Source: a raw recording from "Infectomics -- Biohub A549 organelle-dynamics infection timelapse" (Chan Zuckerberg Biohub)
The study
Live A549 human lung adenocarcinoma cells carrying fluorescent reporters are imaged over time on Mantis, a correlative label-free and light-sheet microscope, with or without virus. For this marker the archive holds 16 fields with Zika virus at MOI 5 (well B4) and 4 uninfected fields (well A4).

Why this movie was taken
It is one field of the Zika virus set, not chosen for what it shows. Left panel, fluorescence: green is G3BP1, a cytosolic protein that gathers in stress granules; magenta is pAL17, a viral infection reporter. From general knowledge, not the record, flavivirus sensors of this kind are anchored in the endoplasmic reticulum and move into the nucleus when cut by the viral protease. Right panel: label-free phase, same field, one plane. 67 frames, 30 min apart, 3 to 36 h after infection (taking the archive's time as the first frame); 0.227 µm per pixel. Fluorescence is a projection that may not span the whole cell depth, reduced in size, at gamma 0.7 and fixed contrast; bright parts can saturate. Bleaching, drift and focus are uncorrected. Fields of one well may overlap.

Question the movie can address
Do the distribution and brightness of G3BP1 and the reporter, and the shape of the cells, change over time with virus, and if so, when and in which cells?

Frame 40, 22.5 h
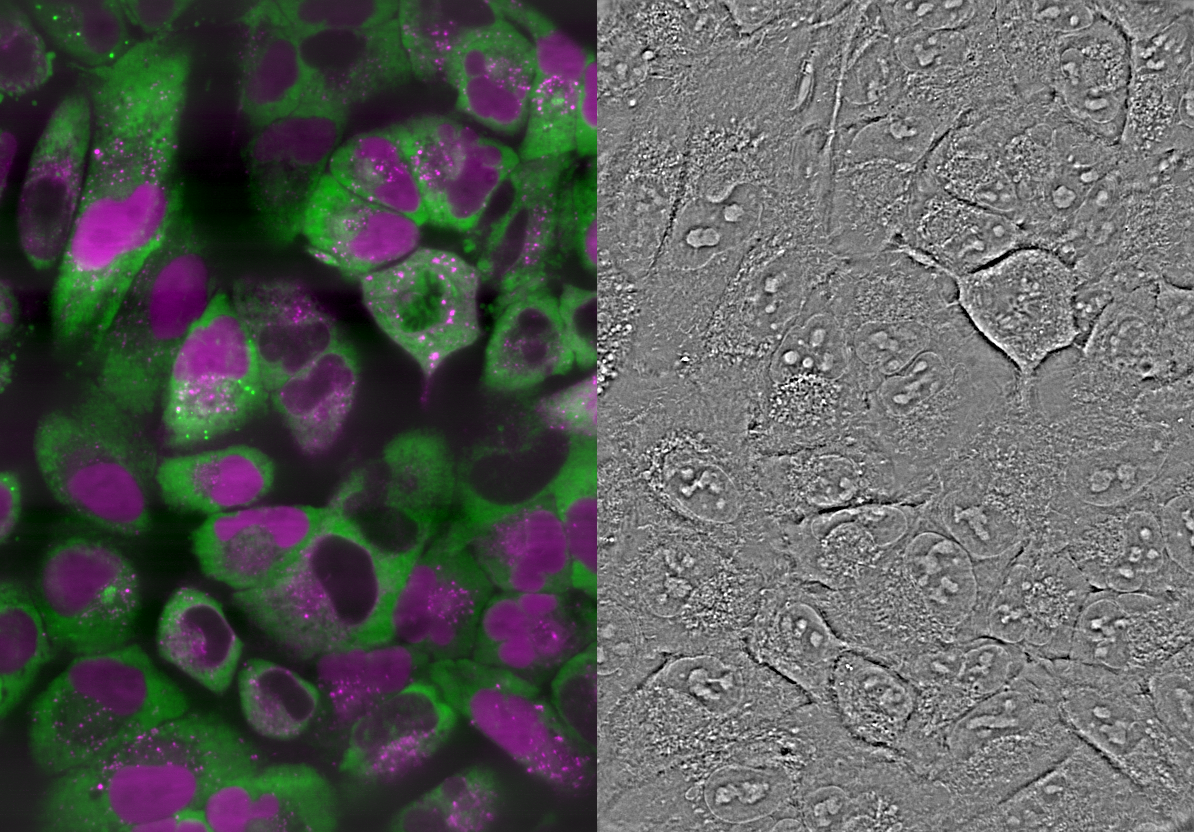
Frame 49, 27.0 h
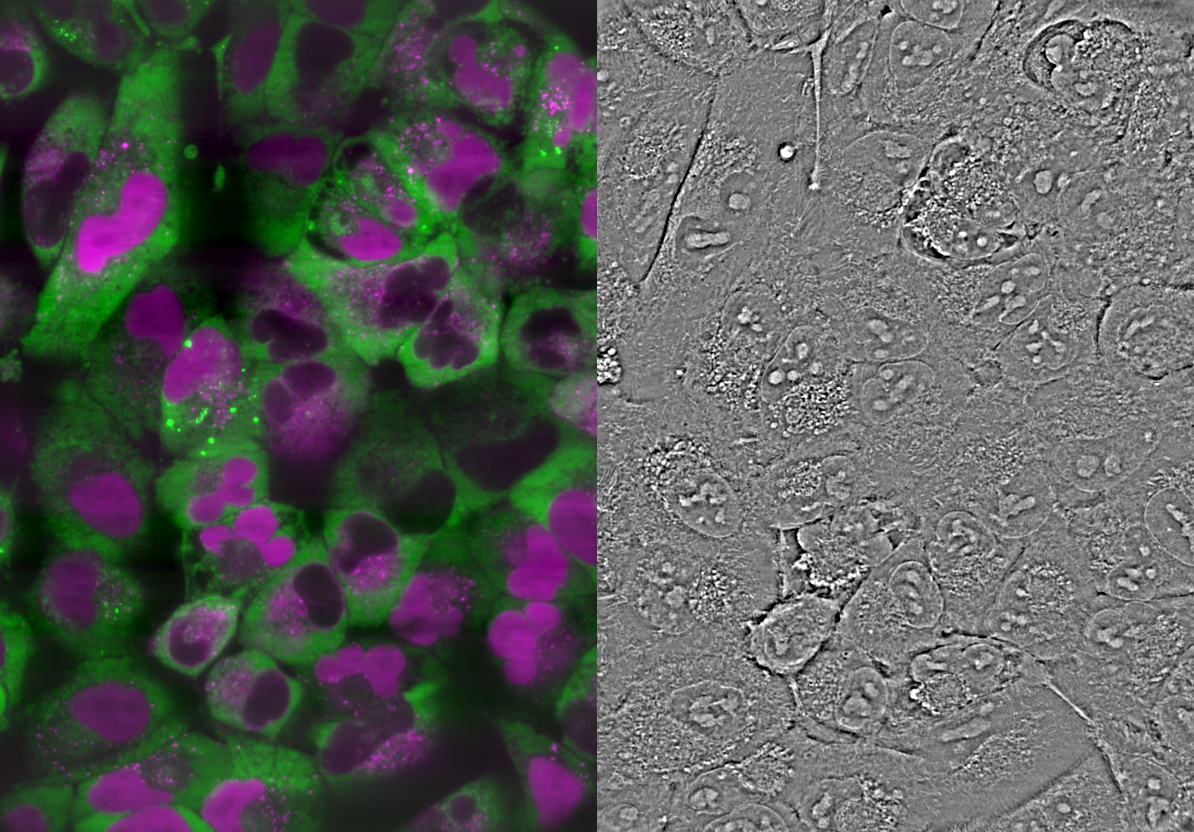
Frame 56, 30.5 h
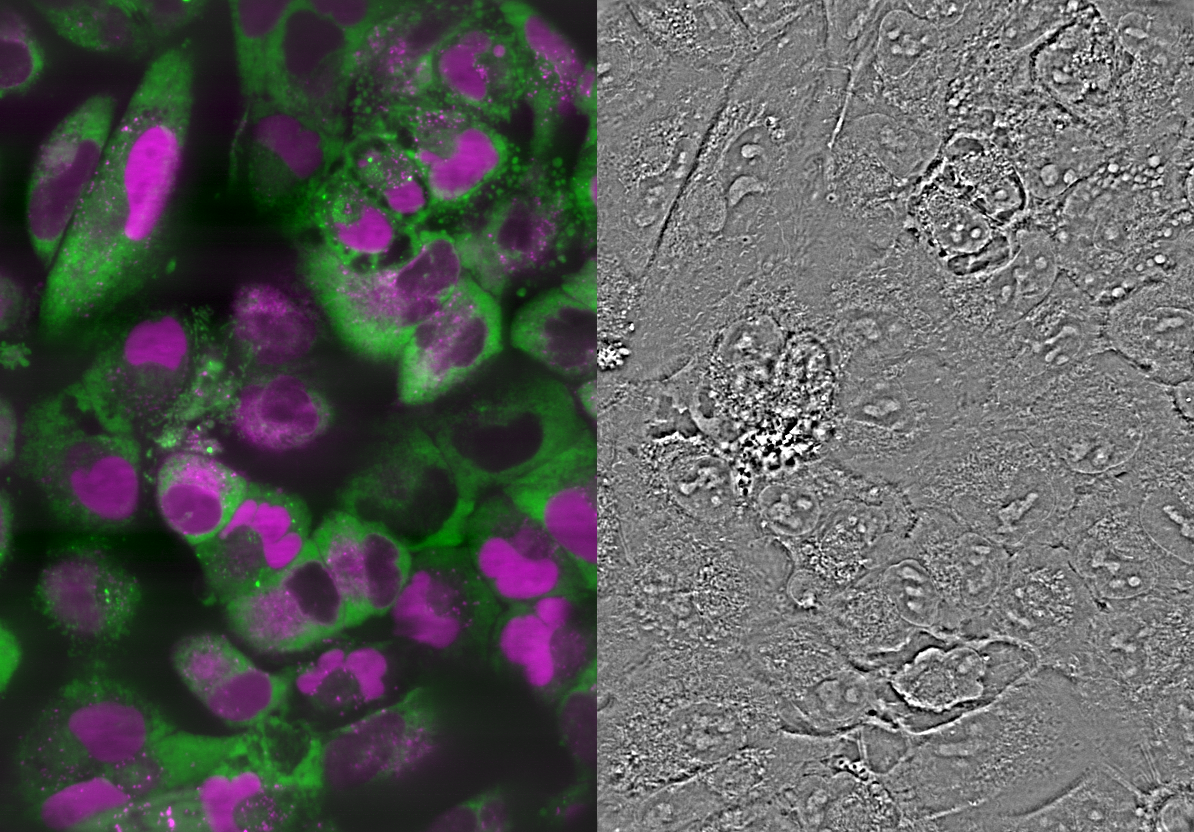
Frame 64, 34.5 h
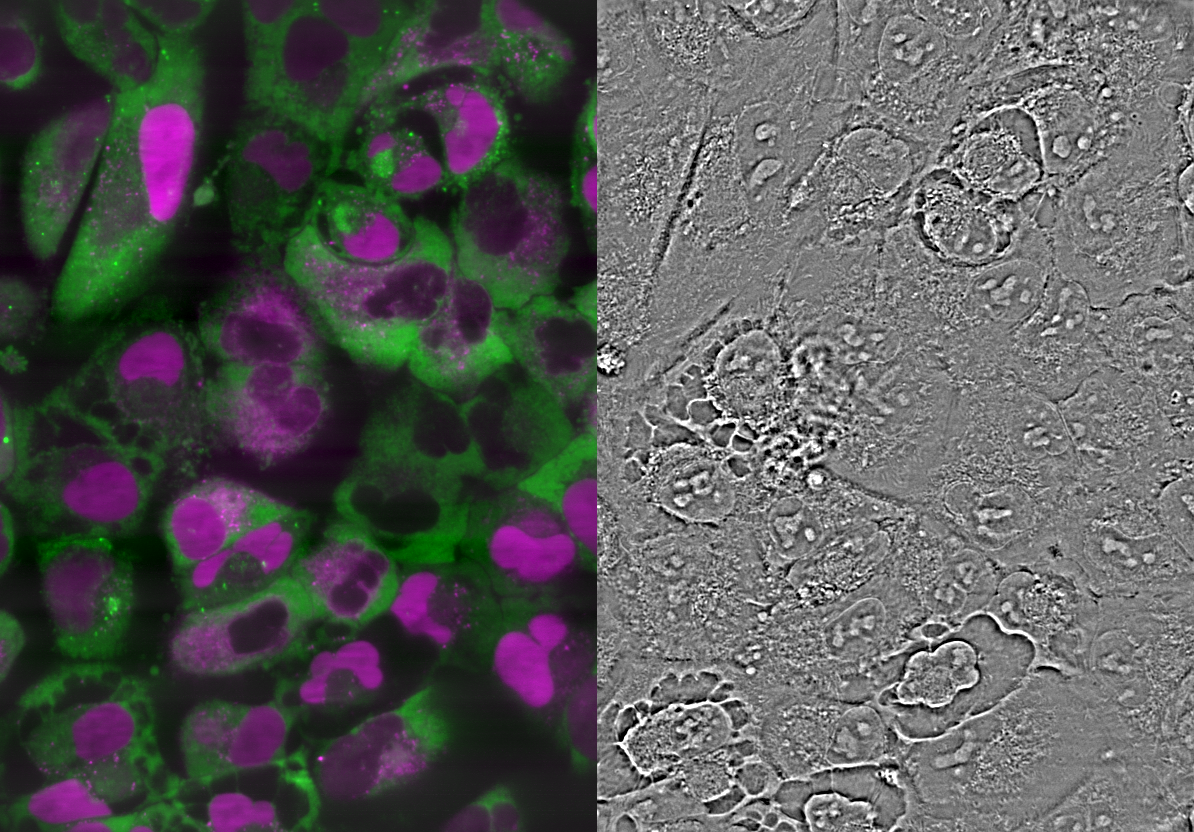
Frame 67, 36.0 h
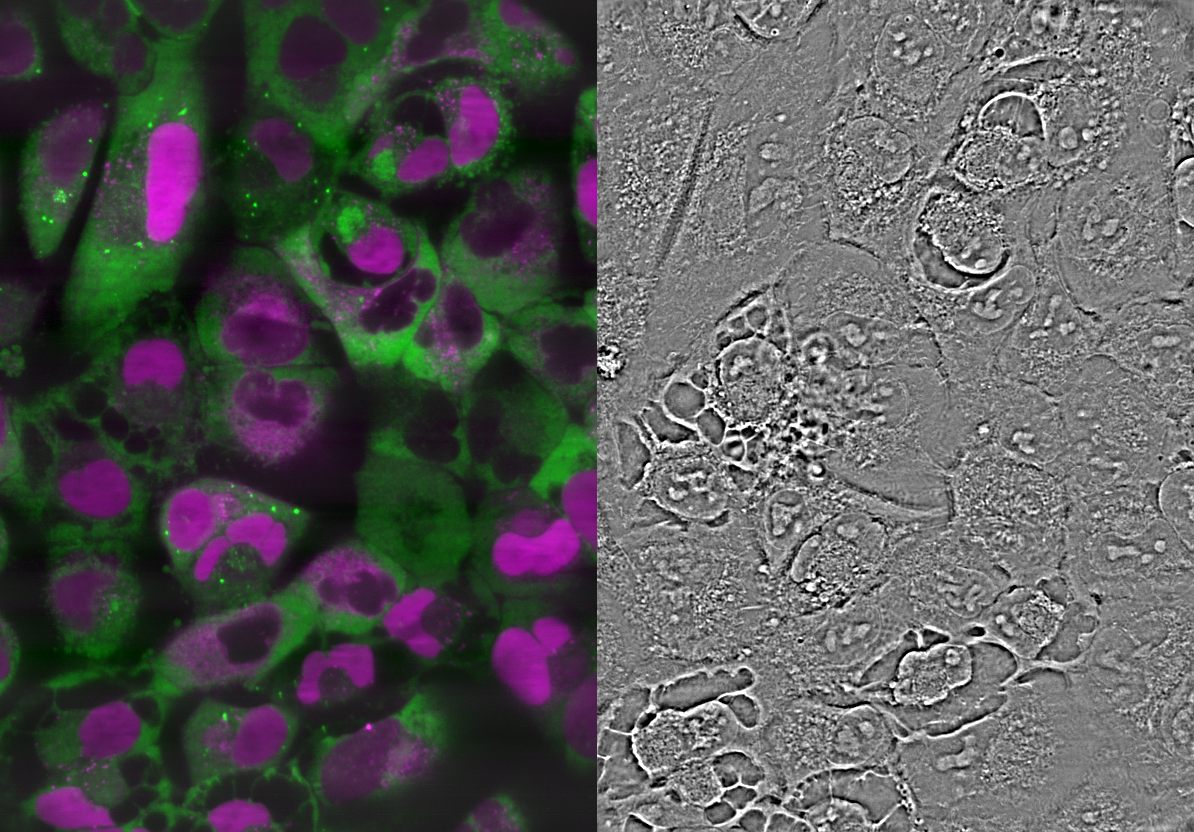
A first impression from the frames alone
A living protease-positive cell may be enclosed by a protease-negative neighbour. Seen: at 31 h a G3BP1-poor crescent lies between the two cells. By 34 to 36 h it curves around the compact cell, a thin G3BP1-containing rim lies outside it and seems to join the dim cell's cytoplasm, and the dim nucleus is pushed aside. The inner nucleus keeps its pAL17. Inference: this could be entosis-like cell-in-cell invasion or engulfment of an infected cell before it dies, which would expose the outer cell to virus. The notes rate a giant vacuole within one cell as at least as likely, but continuity of the rim with a cell that has its own dim nucleus would favour enclosure. A projection cannot exclude one cell lying on top of the other.

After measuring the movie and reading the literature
Infected cell holds giant vacuole, not swallowed
One Zika-infected lung cell that looks swallowed by its neighbour is better explained as a cell with large clear vacuoles in its own cytoplasm, a known effect of this virus, although without depth sections swallowing cannot be ruled out.

The test that would settle this, depth sections with a membrane dye, cannot be run here. What follows concerns one cell.

The picture is real. From 31 to 36 h a dark crescent, nearly free of G3BP1, lies against the reporter-positive nucleus and at its largest curves around it, with a G3BP1-containing rim outside. The nucleus keeps 83% of its reporter signal. What matters is who owns the rim.

Most evidence says the positive cell does. First, history: small vacuoles appear in this cell and in the positive cell beside it at 23.5-24.5 h, on the side away from the supposed host; by frame 46 one lies on the lower side with a border line outside it. Second, the border: facing the dim cell's bright lobe, a G3BP1 dip separates rim and lobe in 60 of 77 directions over seven frames. The same detector, run outward from a vacuole into a cell's own broad cytoplasm in another field, finds a dip in 16 of 54. Tissue beyond the target's rim is 1.27-1.49 times as bright in six of seven frames, against 0.99-1.13 in that control. The rim carries less reporter than the tissue beyond it in nine of ten frames measured. Third, the crescent shrinks and returns instead of advancing.

Some measurements go the other way. Frame 60 shows no brightness step in the matched test, frame 64 shows a dip in only four of eleven directions, the control itself has dips in 30%, and frame 57 has the reporter order reversed and would also fit a fluid pocket between cells. The border is not visible at every angle, and a projection can make two cells look joined.

Vacuoles of this kind occur in all three Zika fields, in about 8, at least 5 and 2-3 cells at 36 h by eye, and were not seen in two uninfected fields at eight frames each. The clearest is a positive cell that gains a ring of vacuoles within its own cytoplasm over about 6 h. I withdraw another example: that ringed cell, present in two overlapping fields, has a second positive cell pressed along it and is ambiguous. All Zika fields share one well, so virus and well are confounded.

Vacuolization of Zika-infected cells is established; the main paper could not be opened. Origin from the endoplasmic reticulum is inferred, not shown. Entosis gives a similar picture, which explains the first reading. No paper accompanies the record. I judge enclosure unsupported, vacuoles about 88% likely, and the finding ordinary.

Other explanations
1. Entosis or engulfment by the dim cell, about 5%. For: crescent round a living cell and an indented neighbour nucleus, as in the classic picture (PMC10907354). Against: border dip and step, pAL17 difference, early onset inside the cell on the far side, a size that rises and falls. In other2/other4 one vacuole-ringed cell has a second positive cell pressed along it, whose nucleus thins and leaves the projection at frames 63-65 while a faint reporter patch stays in the rim. That case is ambiguous and cannot count as a ring without a possible host; its vacuoles also begin as separate small holes in the cell's own cytoplasm.
2. Fluid-filled pocket between the two cells, about 5%. For: as dark as a gap, changes size; frame 57 shows no clear outer line. Against: a rim lies between crescent and border line in several frames.
3. Overlap in depth as sole cause, about 2%. Overlap occurs, but would not make dark spaces seen in both fluorescence and phase. The projection could, however, make a rim look continuous with a cell above or below it.
Artefact: bleaching, drift or display scaling would not create the crescent; focus change may add to its waxing and waning.

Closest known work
Nearest opened: PMC7508361 (passages read): Zika in human myoblasts, caspase-independent effect with paraptosis-like vacuolization. Same: large vacuoles in infected cells. Differs: cell type, electron microscopy, no live reporter.
PMC9555206 (passages read): 217 of 247 (88%) Zika-infected neural progenitors vacuole-positive. Same kind, other cells.
PMC5470047 (Monel et al. 2017; not opened, not in the open collection): its title, as cited in checks, reports massive vacuolization and paraptosis-like death in Zika-infected cells; a check names HeLa, foreskin fibroblasts and astrocytes.
PMC5850402 (passages read): protease-cut nuclear reporter followed live for Zika, A549 among its lines; the searched words gave no passage on vacuoles or engulfment.
PMC10907354 (one passage read): entosis review; inner cell in a large vacuole, outer nucleus crescent-shaped. The look-alike.
PMC5505699, PMC5624876 (openings only): entosis in adherent epithelial cells, no virus.
No paper on engulfment of Zika-infected cells was found.
Left as new: only a live view of the vacuoles in A549 cells with a G3BP1 and protease reporter; no new principle.

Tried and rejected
Withdrawn from my first version: that a ringed cell in other4 stands apart from any neighbour; on zooming in, a second positive cell lies along it, and it is also in other2. Wide-angle dip search mixes cytoplasm and the dim nucleus. Random-line control may cross real borders; replaced by the matched control of a check, which is one cell only. Phase local-contrast area at 36 h, 15-21% in three Zika fields against 12% in two controls, also responds to rounding and edges: weak. Frame 61 dropped (merged nucleus). A check failed on a missing module. Vacuole counts are by eye and not blind.

